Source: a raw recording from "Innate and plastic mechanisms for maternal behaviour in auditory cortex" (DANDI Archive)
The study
The authors imaged calcium in excitatory or inhibitory neurons of the auditory cortex of female mice while playing tones, pup distress calls and calls morphed in tempo. They ask how much of the cortex's sensitivity to pup calls is innate and how experience with pups and oxytocin shape it.

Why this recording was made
It is one of many, made at baseline, at first pup retrieval and 24 h later in virgins co-housed with a mother and litter. This C57BL/6 female was imaged in vivo 24 h after first retrieving. Two-photon imaging shows a calcium indicator (not named) in inhibitory neurons; a cell brightens as calcium rises with firing. One grey panel. Prototypical calls (most common interval between syllables) and non-prototypical calls were played; the session name lists j8a (prototypical), j1a and j3a (non-prototypical), but sound times are not stored. The clip is 58.11 s, 228 frames about 0.26 s apart, from raw frames 457-690 of 1220. A 7-frame running mean (1.8 s) and smoothing blur fast changes; fine flicker is photon noise. Motion and bleaching are uncorrected, contrast is fixed, scale is unknown, and orientation may be rotated or mirrored. The excerpt was not chosen for content and may be uneventful.

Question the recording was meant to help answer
Do inhibitory neurons change their activity while pup calls are played, and does this depend on call type?

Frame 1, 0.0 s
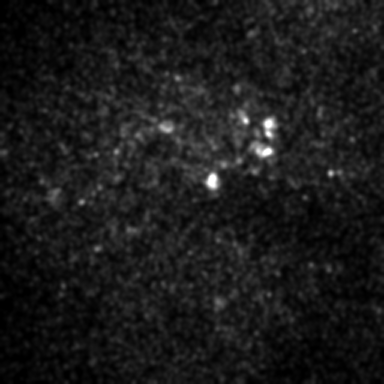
The system is a patch of auditory cortex in an awake-or-not unspecified mouse, seen through its inhibitory interneurons, the minority of cortical cells that release GABA. They receive input from thalamus and neighbouring excitatory cells. In cortex generally, they set the gain and timing of excitatory firing, and spikes open voltage-gated calcium channels, so the indicator brightens within a fraction of a second and fades more slowly as calcium is cleared. The recording asks whether pup calls, at prototypical or altered tempo, shift this activity one day after the female first retrieved a pup.

At this moment signal is concentrated in a few cells: a compact, very bright body stands alone near a tight group of bright bodies, while a dimmer neighbour shows a brighter crescent at its edge, probably cytoplasm around an indicator-poor nucleus. Sparse labelling fits an interneuron population, with unlabelled excitatory cells presumably filling much of the dark tissue. Beaded rows of faint points are probably dendrites or axons crossing the focal plane.

One frame cannot separate high calcium from strong indicator expression, or, for the brightest bodies, from autofluorescent or indicator-overfilled cells. Only rises and falls from here will reveal firing, and without sound times they cannot be assigned to a call.

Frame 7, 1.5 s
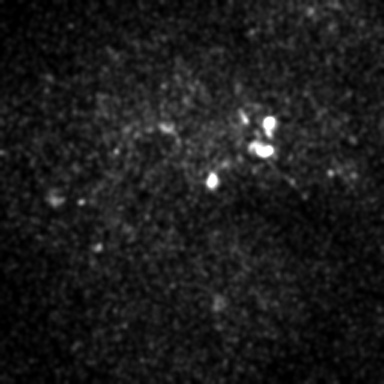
Calcium is rising in at least three inhibitory neurons, most simply because they have begun to fire more. In the tight group, the upper body brightens by about a third, and the lower body brightens first in its lobe nearest a thin process and then in the adjoining lobe, until each body looks like a continuous bright mass. The thin process leading away from the lower body brightens with that first lobe; it is probably its dendrite, with spikes carrying calcium entry out of the soma. A neuron far to the side also brightens, by about 40%. The 1.8 s averaging could turn an abrupt burst into this ramp, so onset time and speed are uncertain.

The slender neighbour and the crescent-edged cell change little, so the rise is selective rather than a field-wide increase. The solitary body also holds steady, but it may be at the display ceiling, hiding any change. The cells keep their places to within about a tenth of a soma's width, which makes sideways movement an unlikely cause, although a slight focal shift could still contribute. Shared excitatory drive could explain rises in several neurons at once, whether call-evoked or spontaneous.

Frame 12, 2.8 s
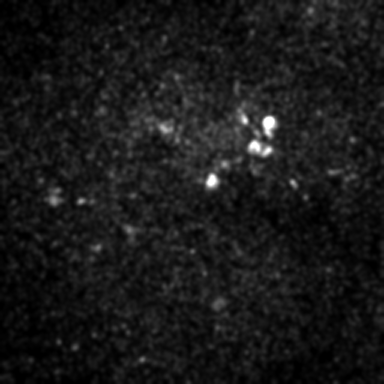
The two halves of the lower body are probably separate inhibitory neurons firing one after the other. The lobe nearest the thin process dims by about a third from about 2.0 s, as expected when a burst of spikes ends and pumps and exchangers clear the ion, while the adjoining lobe goes on brightening until about 2.6 s, so a dark gap opens between them. Opposite changes side by side are hard to explain by a single soma. The process fades with the dimming lobe, which supports its belonging to it, although separate bright spots, possibly varicosities, persist farther along.

The upper body and the distant neuron far to the side remain bright, though the upper body may be held at the display ceiling. The solitary body begins to dim and the rim of the crescent-edged cell weakens slightly. The cells have not shifted sideways by more than about a tenth of a soma's width, so movement is not needed for the opposite changes, but a small change in depth cannot be excluded. None of this identifies a call response.

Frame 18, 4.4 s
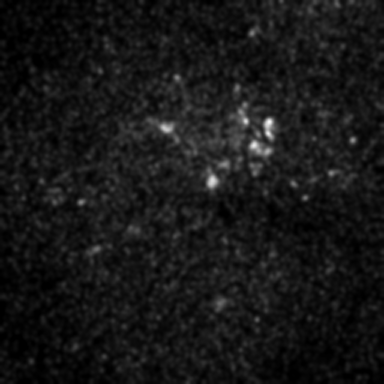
Calcium is probably falling together in several inhibitory neurons, as expected when shared firing stops and the ion is cleared. Within about 1.5 s the upper body, both lobes of the lower pair and the solitary body lose roughly a third to nearly half of their signal, and the distant neuron far to the side loses about half and now looks like a thin ring. The diffuse signal between cells, which comes from fine processes, drops as well. As the upper body dims it narrows from a round mass to an elongated, notched profile, because its lower spot falls less than the rest.

The formerly crescent-edged cell does not take part: it keeps its brightness and appears as a tapered body with processes at both ends, while more beads show along the slender neighbour and a faint ring-like profile appears just below the lower pair. These details could mean a small change of depth, which would also dim somata. However, the cells stay in place and the faint background structures keep their pattern, so a shared fall in calcium after a shared rise is the simpler account. Whether a call drove it cannot be told.

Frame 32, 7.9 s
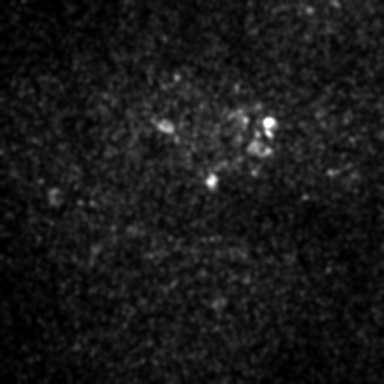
A neuron in the tight group is probably firing again. The upper body separates into two spots by about 5 s; its top spot then almost doubles in brightness and swells into a round profile, mostly after 6 s, while the lower spot and the lower pair change much less. It brightens in place, with the cells shifting by less than a tenth of a soma's width, so selective calcium entry is the simplest reading. The swelling is partly the signal reaching the display ceiling.

Other inhibitory neurons change on their own schedules. The slender neighbour's brightest bead peaks near 6.3 s and then fades by about half. The distant ring-shaped cell dims until about 6.7 s and then brightens. The tapered cell brightens by about a quarter and broadens into an oval with a brighter rim, and the solitary body partly recovers. Separate timings are expected of neurons with different inputs, and would be odd if one movement in depth drove them all. Some depth change remains possible, since the left part of the lower pair turns from a bright spot into a dim, hollow profile, as at the level of a nucleus where many calcium indicators are excluded. No call response can be assigned.

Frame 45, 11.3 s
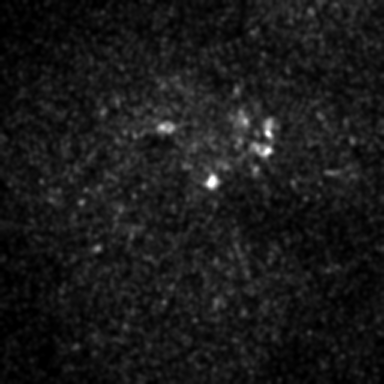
One inhibitory neuron of the tight group falls quiet as its neighbour starts to fire. The top spot of the upper body stays bright until about 10 s and then loses half its signal, returning the upper body to an elongated, notched profile, while the right lobe of the lower pair more than doubles from about 10.5 s. Both changes happen in place, with no measurable sideways shift and no change in the pattern of faint structures around them, so calcium clearance in one cell and entry in the other is the most direct reading. Mutual inhibition between them could produce the alternation, but so could unrelated inputs.

The left lobe hardly changes, which again favours two cells in the lower pair. The distant ring-shaped cell fades mostly before 10.5 s, as its earlier rise decays, and the solitary body gains slightly. A faint beaded process, probably a dendrite, reappears beside the formerly tapered cell from about 9.7 s, and thin neurites come into view elsewhere, so a small change in depth may accompany the firing. No call response can be assigned.

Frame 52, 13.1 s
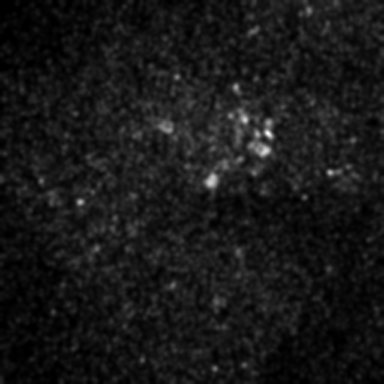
The neuron forming the right lobe of the lower pair probably completes a calcium transient. It stays very bright until about 12.5 s and then loses about a third of its signal by 13.1 s, still in the same place, leaving the pair as a dimmer, rimmed profile. Its adjoining lobe hardly changes, and the bright event occupies only one half of the pair. In the upper body the top spot fades to its weakest so far while the lower spot stays bright, so these two also behave as separate cells or compartments.

The formerly tapered cell dims by about a third into a small ring and the solitary body also fades, mostly after 12 s. Falling calcium could do this, with the indicator-poor nucleus showing as the cytoplasm dims. A slight change of depth is the alternative, supported by a beaded neurite, probably a dendrite or axon, that strengthens between the solitary body and the lower pair while a straight neurite farther away disappears. The faint structures over the rest of the field otherwise keep their pattern, so a large shift of the plane is unlikely. No call response is identifiable.

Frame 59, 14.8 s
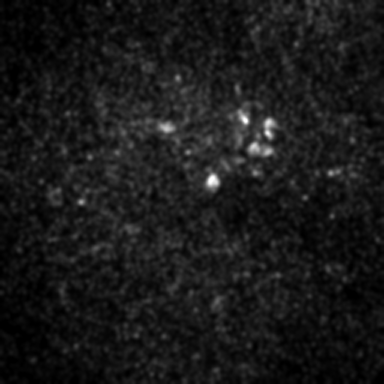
Calcium is probably rising in several inhibitory neurons at about the same time. Mostly after 13.8 s, the solitary body, the top spot of the upper body, the left lobe of the lower pair and the slender neighbour all brighten, by about a third to a doubling, in their former places. The right lobe does not join in and goes on dimming, so the lower pair shows as two lobes again, with the left now the brighter; this favours two neurons over one soma around a nucleus.

Shared excitatory drive to a subset of interneurons would explain the near-simultaneous rise, but neurons firing independently would sometimes coincide like this. Movement in depth could also change several cells at once: the beaded neurite beside the solitary body breaks up and fades, and the formerly tapered cell loses its hollow centre and becomes a compact, filled profile. The cells have not shifted sideways, however, and the surrounding pattern of faint structures is unchanged, so firing is the better reading. No call response can be assigned.

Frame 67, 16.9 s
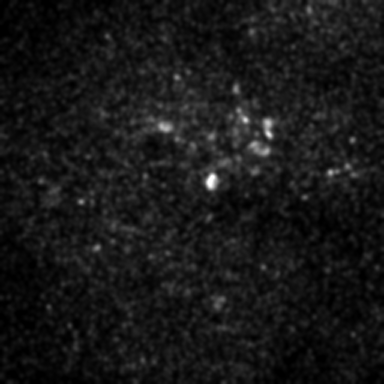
The inhibitory neurons that brightened together pass their peak and most begin to dim, as expected when firing slows and calcium is cleared. The slender neighbour, the top spot of the upper body and the left lobe of the lower pair peak between about 15.1 and 15.9 s and lose about a third of their peak signal by 16.9 s, each in its former place. The slender neighbour thins into small beads as it dims, and the two lobes of the lower pair become similar in brightness and merge into a curved rim. The solitary body becomes narrower and more sharply bounded and stays very bright, dimming only slightly at the end.

The rise and fall together last about 3 s, including the 1.8 s averaging, which suits a short burst of firing. The formerly tapered cell and the right lobe show no such peak, so this is a subset of the neurons and not a population-wide response. Some extra beads along a neurite on the other side of the group allow a small depth change as well. Without sound times, the event cannot be assigned to a call.

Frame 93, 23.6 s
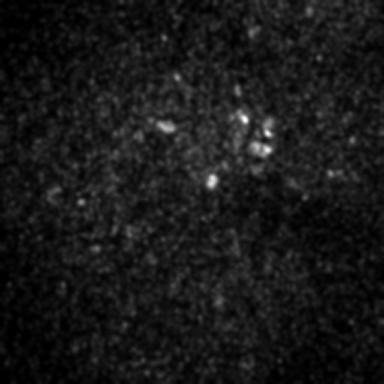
Inhibitory neurons are probably firing one after another here, in an order of their own. The distant ring-shaped neuron brightens at about 19–20 s and fades by 21.5 s. The solitary body dims, recovers to a peak near 20.5 s and dims again. The slender neighbour's main bead is dim until about 20.2 s, then brightens by more than half, reaching its peak near 23 s in the same place. The right lobe of the lower pair nearly doubles between about 21.5 and 23.6 s, with a smaller rise in the left lobe.

The top spot of the upper body loses the last of its earlier rise and stays dim from about 18 s, while the lower spot beside it stays bright throughout, so these behave as separate cells or compartments. The formerly tapered cell holds its brightness and changes mainly in outline. A process beside the solitary body appears briefly near 19.2 s, which could reflect a small depth movement or calcium in that process. The cells otherwise stay in place to within about a tenth of a soma's width, and changes at such different times are hard to derive from one movement. Only a subset of cells brightens at any moment, and the rises cannot be tied to a call.

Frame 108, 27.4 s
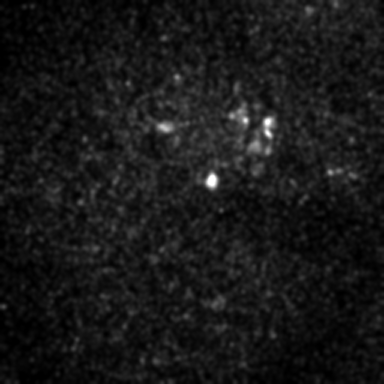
The two rises of the last interval decay as calcium transients would, and the top spot of the upper body fires in its turn. The slender neighbour's main bead and the right lobe of the lower pair each lose about half of their signal between roughly 24 and 26 s, in place. The bead gives way to a loose cluster of spots and the pair to a curved rim, probably because fainter neighbouring structures show once the bright source dims, although a small change in section could contribute.

The top spot brightens from about 24.8 s and more than doubles by 27 s, in the same place, while the lower spot below it changes little. It starts while the solitary body is still near its low and both are bright by about 27 s, so some shared drive is possible. The tapered cell is steady, and the distant ring-shaped cell loses a little signal. A short process beside the solitary body appears and disappears, which leaves some room for refocusing, but the cells have not moved sideways. No call response can be assigned.

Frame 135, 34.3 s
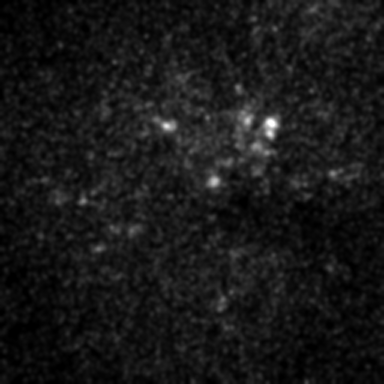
The top spot of the upper body completes a calcium transient, and then the tissue begins to move. The top spot loses more than half of its signal between about 27.5 and 29.5 s while the lower spot stays bright, as clearance after firing would produce, and the cells are still in place at that stage. The beaded neurite between the solitary body and the lower pair is stronger from about 28.4 s, so a small depth change may overlap. The solitary body peaks near 30 s and then fades steadily after about 30.7 s.

From about 33.5 s the whole set of cells slides sideways, by roughly a tenth of a soma's width at 34.3 s and still moving, which firing cannot cause. The top spot brightens sharply at just this time, to about twice its level at 33 s, and the formerly tapered cell changes from dim and hollow to compact and bright. New faint spots appear far from the group from about 32 s. Firing could underlie the two rises, perhaps with a body movement, but a new section through the somata could as well, so they are weaker evidence than rises seen while the tissue was still. No call response can be assigned.

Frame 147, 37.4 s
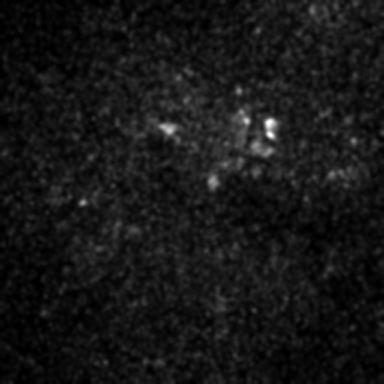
The tissue is displaced sideways and partly settles back, so brightness changes here are hard to read as firing. The cells reach their farthest point near 35 s, about a quarter of a soma's width from where they were, and have returned roughly halfway by 37.4 s. The beaded neurite between the solitary body and the lower pair is clearest near 35.8–36.4 s and then weakens, the faint spots far from the group fade, and the pattern of background structures is altered, all fitting a new optical section during the movement.

In the upper body, the top spot is near the display ceiling until about 36.5 s and then starts to dim, while the lower spot dims near 35.5 s and brightens again after 36.4 s. The formerly tapered cell stays bright but changes from compact to wedge-shaped after about 36 s, and the lower pair strengthens slightly. These changes follow the displacement and its reversal, so section is at least as good an explanation as calcium. The solitary body does not recover as the tissue returns; either the depth has not been restored or calcium in that cell has truly fallen. Nothing can be assigned to a call.

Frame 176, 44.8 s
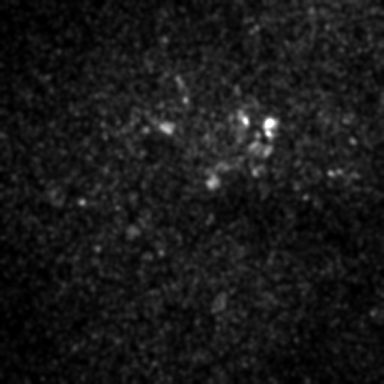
The top spot of the upper body loses signal and then recovers sharply, and this is one of the clearest calcium changes because the tissue has settled. It dims by 39.9 s, is weakest near 41–43 s, and rises about two and a half-fold between 43 and 44.5 s, while the lower spot of the same body stays comparatively bright. Fading over a few seconds fits calcium clearance, and a rise as brief as the 1.8 s averaging fits an abrupt onset of firing; independent behaviour suggests two cells or compartments. The cells move only about a tenth of a soma's width and the background pattern resembles that before the 35 s displacement.

The slender neighbour's bright bead gains signal gradually and stretches obliquely, the solitary body recovers slightly from its low near 38.5 s, and the lower pair changes little. The formerly tapered cell shows thin processes by 41–42 s, a faint oval profile, probably another soma, strengthens far below the group from about 41 s, and a separate beaded neurite appears at 44.8 s, so slight depth changes or local calcium in those structures may also be present. No population-wide response is visible, and none can be assigned to a call.

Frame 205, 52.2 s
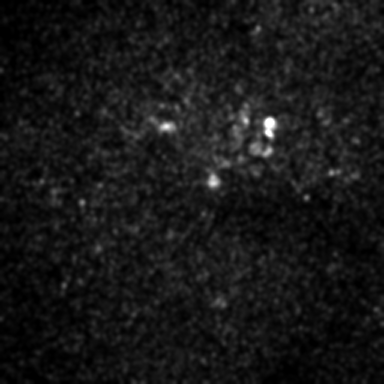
The top spot of the upper body loses and regains signal once more, and the loss begins before the tissue moves. It dims from about 45.5 s and is weakest near 47.4 s, as calcium clearance after firing would produce, with the cells still in place until about 47 s. The whole set of cells then slides sideways by about a sixth of a soma's width, farthest near 48.5 s, and is back by about 50 s. The top spot recovers during and after this jolt and reaches the display ceiling by 50.9–52.2 s, so a renewed burst of firing and a changed section both contribute possible explanations to the rise, but movement does not account for the start of the fall.

The solitary body elongates and stays dim around the jolt, then becomes compact and brighter, peaking near 51.2 s. The lower spot is weak near 50.3 s and bright by 52 s, and the lower pair, a bar near 47.4 s, is two lobes again at the end. This late brightening of several cells comes after the tissue has settled, so shared drive is possible. The slender neighbour's bead holds through the dip and then fades, and the formerly tapered cell shows a process, probably a dendrite, from 48.6 s. No population-wide response is visible and none can be assigned to a call.

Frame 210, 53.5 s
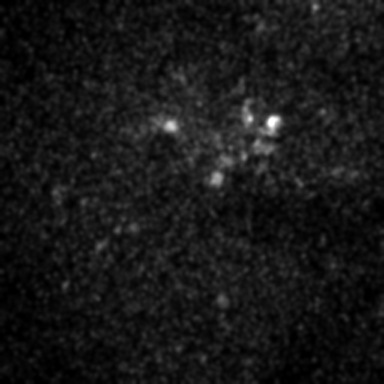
The tissue is moving sideways again, and probably in depth. The solitary body, the formerly tapered cell and the upper body all shift in the same direction, mostly after 52.7 s and by more than a quarter of a soma's width at 53.5 s, which firing cannot cause. As they shift, the solitary body dims and blurs, the lower pair fades into one uneven patch, and the beaded neurite between them re-emerges by about 53.0 s, all fitting a new optical section. The slender neighbour also stretches into a thin hook, and faint spots, possibly other neurites, appear far from the group.

In the upper body, the lower spot loses about 40% of its signal while the top spot stays bright. Calcium clearance in one of two cells could do this, but the same combination, top bright, lower dim and neurite in view, occurred near 35–36 s, when the tissue was displaced in the same direction. Its return favours a change of section over a calcium change in the lower spot. No call response can be assigned.

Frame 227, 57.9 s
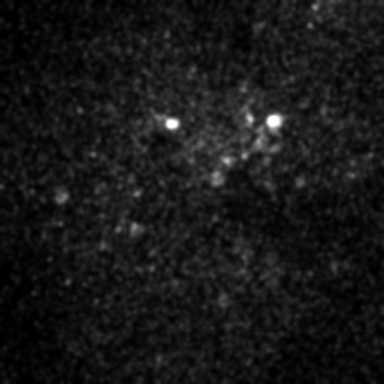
Two inhibitory neurons gain signal strongly just after the tissue has jumped to a new position, and firing and a new section cannot be cleanly separated. The sideways shift is complete by about 54.3 s, when the cells sit about half a soma's width from where they were, and they stay displaced. The formerly tapered cell brightens by more than half, mostly between about 53.8 and 55.3 s, and becomes compact as a thin process, probably a dendrite, sharpens on its far side. The top spot of the upper body swells between about 54.8 and 56.3 s, reaches the display ceiling and begins to dim by the end. These rises are staggered, and the second comes after the main shift, which favours firing for the top spot; the tapered cell's rise overlaps the shift and is less secure.

Other structures do not follow. The left part of the lower pair brightens and is fading again by 57 s, the solitary body fades after about 56.3 s towards a faint, uneven profile, its neighbouring neurite is clearest near 54.3–55.0 s, and the slender neighbour dims. A faint round profile below the group comes and goes, and the distant ring-shaped cell reappears by 57.1 s. The background pattern also differs from earlier, so depth has probably changed.

There is therefore no population-wide response here. Without motion correction and sound times, this interval neither shows nor excludes call-evoked inhibition or a call-type difference.

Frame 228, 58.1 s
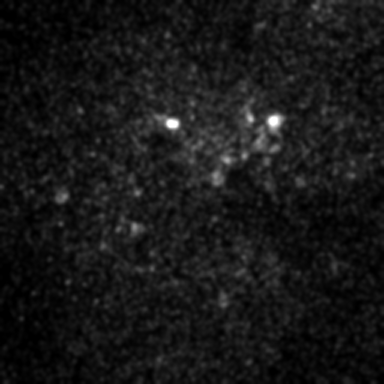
The inhibitory neurons barely change in this last quarter-second, which is too short, given the 1.8 s averaging, to show the course of a calcium transient. The one candidate is the top spot of the upper body: its bright core shrinks a little and a dimmer fringe shows around it, continuing the slight dimming that had already begun. Calcium clearance after firing could begin this way, but so could a small move out of focus, since the tissue is still displaced, and one frame cannot separate them.

The formerly tapered cell keeps its compact soma and far-side process, the solitary body stays faint and uneven, and the distant ring-shaped cell remains in view. Any change is therefore local rather than a shared fall in inhibitory activity, and it cannot be assigned to a call.

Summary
Inhibitory interneurons of auditory cortex release GABA onto their neighbours and, in cortex generally, set the gain and timing of excitatory firing. Their spikes admit calcium, which brightens the indicator, and clearance then dims it. Here signal is concentrated in a few somata and beaded neurites. Over the first 33 s the cells stayed in place to within about a tenth of a soma's width and the faint structures around them kept nearly the same pattern, while individual cells rose and fell several-fold, so most of these changes are best read as calcium transients, with small depth changes as a possible contribution. Several cells were bright together near 1.5–2.5 s and dimmed together by about 5 s. After that they mostly followed separate schedules: the right lobe of the lower pair near 12 and 24 s, the slender neighbour near 6, 15 and 23 s, and the upper body's top spot near 8, 15.6, 27 and 45 s. The tissue slid sideways near 35 s and 48.5 s and partly or wholly returned, and after 52.7 s it moved by about half a soma's width and stayed there. The formerly tapered cell and top spot then brightened while the solitary body faded.

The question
This movie shows inhibitory neurons changing their activity, but it does not show whether pup calls cause the changes. The best evidence for firing comes from periods when the tissue was still: the right lobe's transient (10.5–13 s), the slender neighbour's (20–25.6 s), and the top spot's rises near 8, 27 and 43–44.5 s. In another recording of the same field the top spot and the left lobe again rose and fell repeatedly and separately, which supports their being active neurons. Brightening during or just after the sideways shifts, including the formerly tapered cell's at 53.8–55.3 s, is less secure. Without sound times no event can be assigned to a call, and prototypical and non-prototypical calls cannot be compared. Apart from the shared brightness of the first seconds, no rise spanned most of the cells; brief or sparse responses are not excluded.

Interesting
1. The upper body's two spots vary separately: the top spot changes about fivefold in the first 33 s while the lower changes less than twofold, with almost no relation between them after the first seconds. They are probably two adjoining cells, or a soma beside a process of another. I am confident of the separate variation and moderately confident that it is calcium. A structural z-stack and a calcium-insensitive second label would test this.

2. The shared brightness near 1.5–2.5 s, followed by a shared fall, is more coincident than independent firing would be expected to give; later coincidences, such as that near 15 s, are not. It may be a response to a sound, a spontaneous network event or a brief change in depth. Aligning many such events to sound times would tell these apart.

3. The three sideways shifts probably mark body movements, though the animal was not seen. In mouse auditory cortex, movement engages a disinhibitory interneuron circuit, and most studies report reduced spiking (PMC6751373), so behaviour could confound call responses as well as the image. The displacements are clear; the link to behaviour is a guess. Filming the animal and its pupil, and comparing shifts with and without calls, would test it.

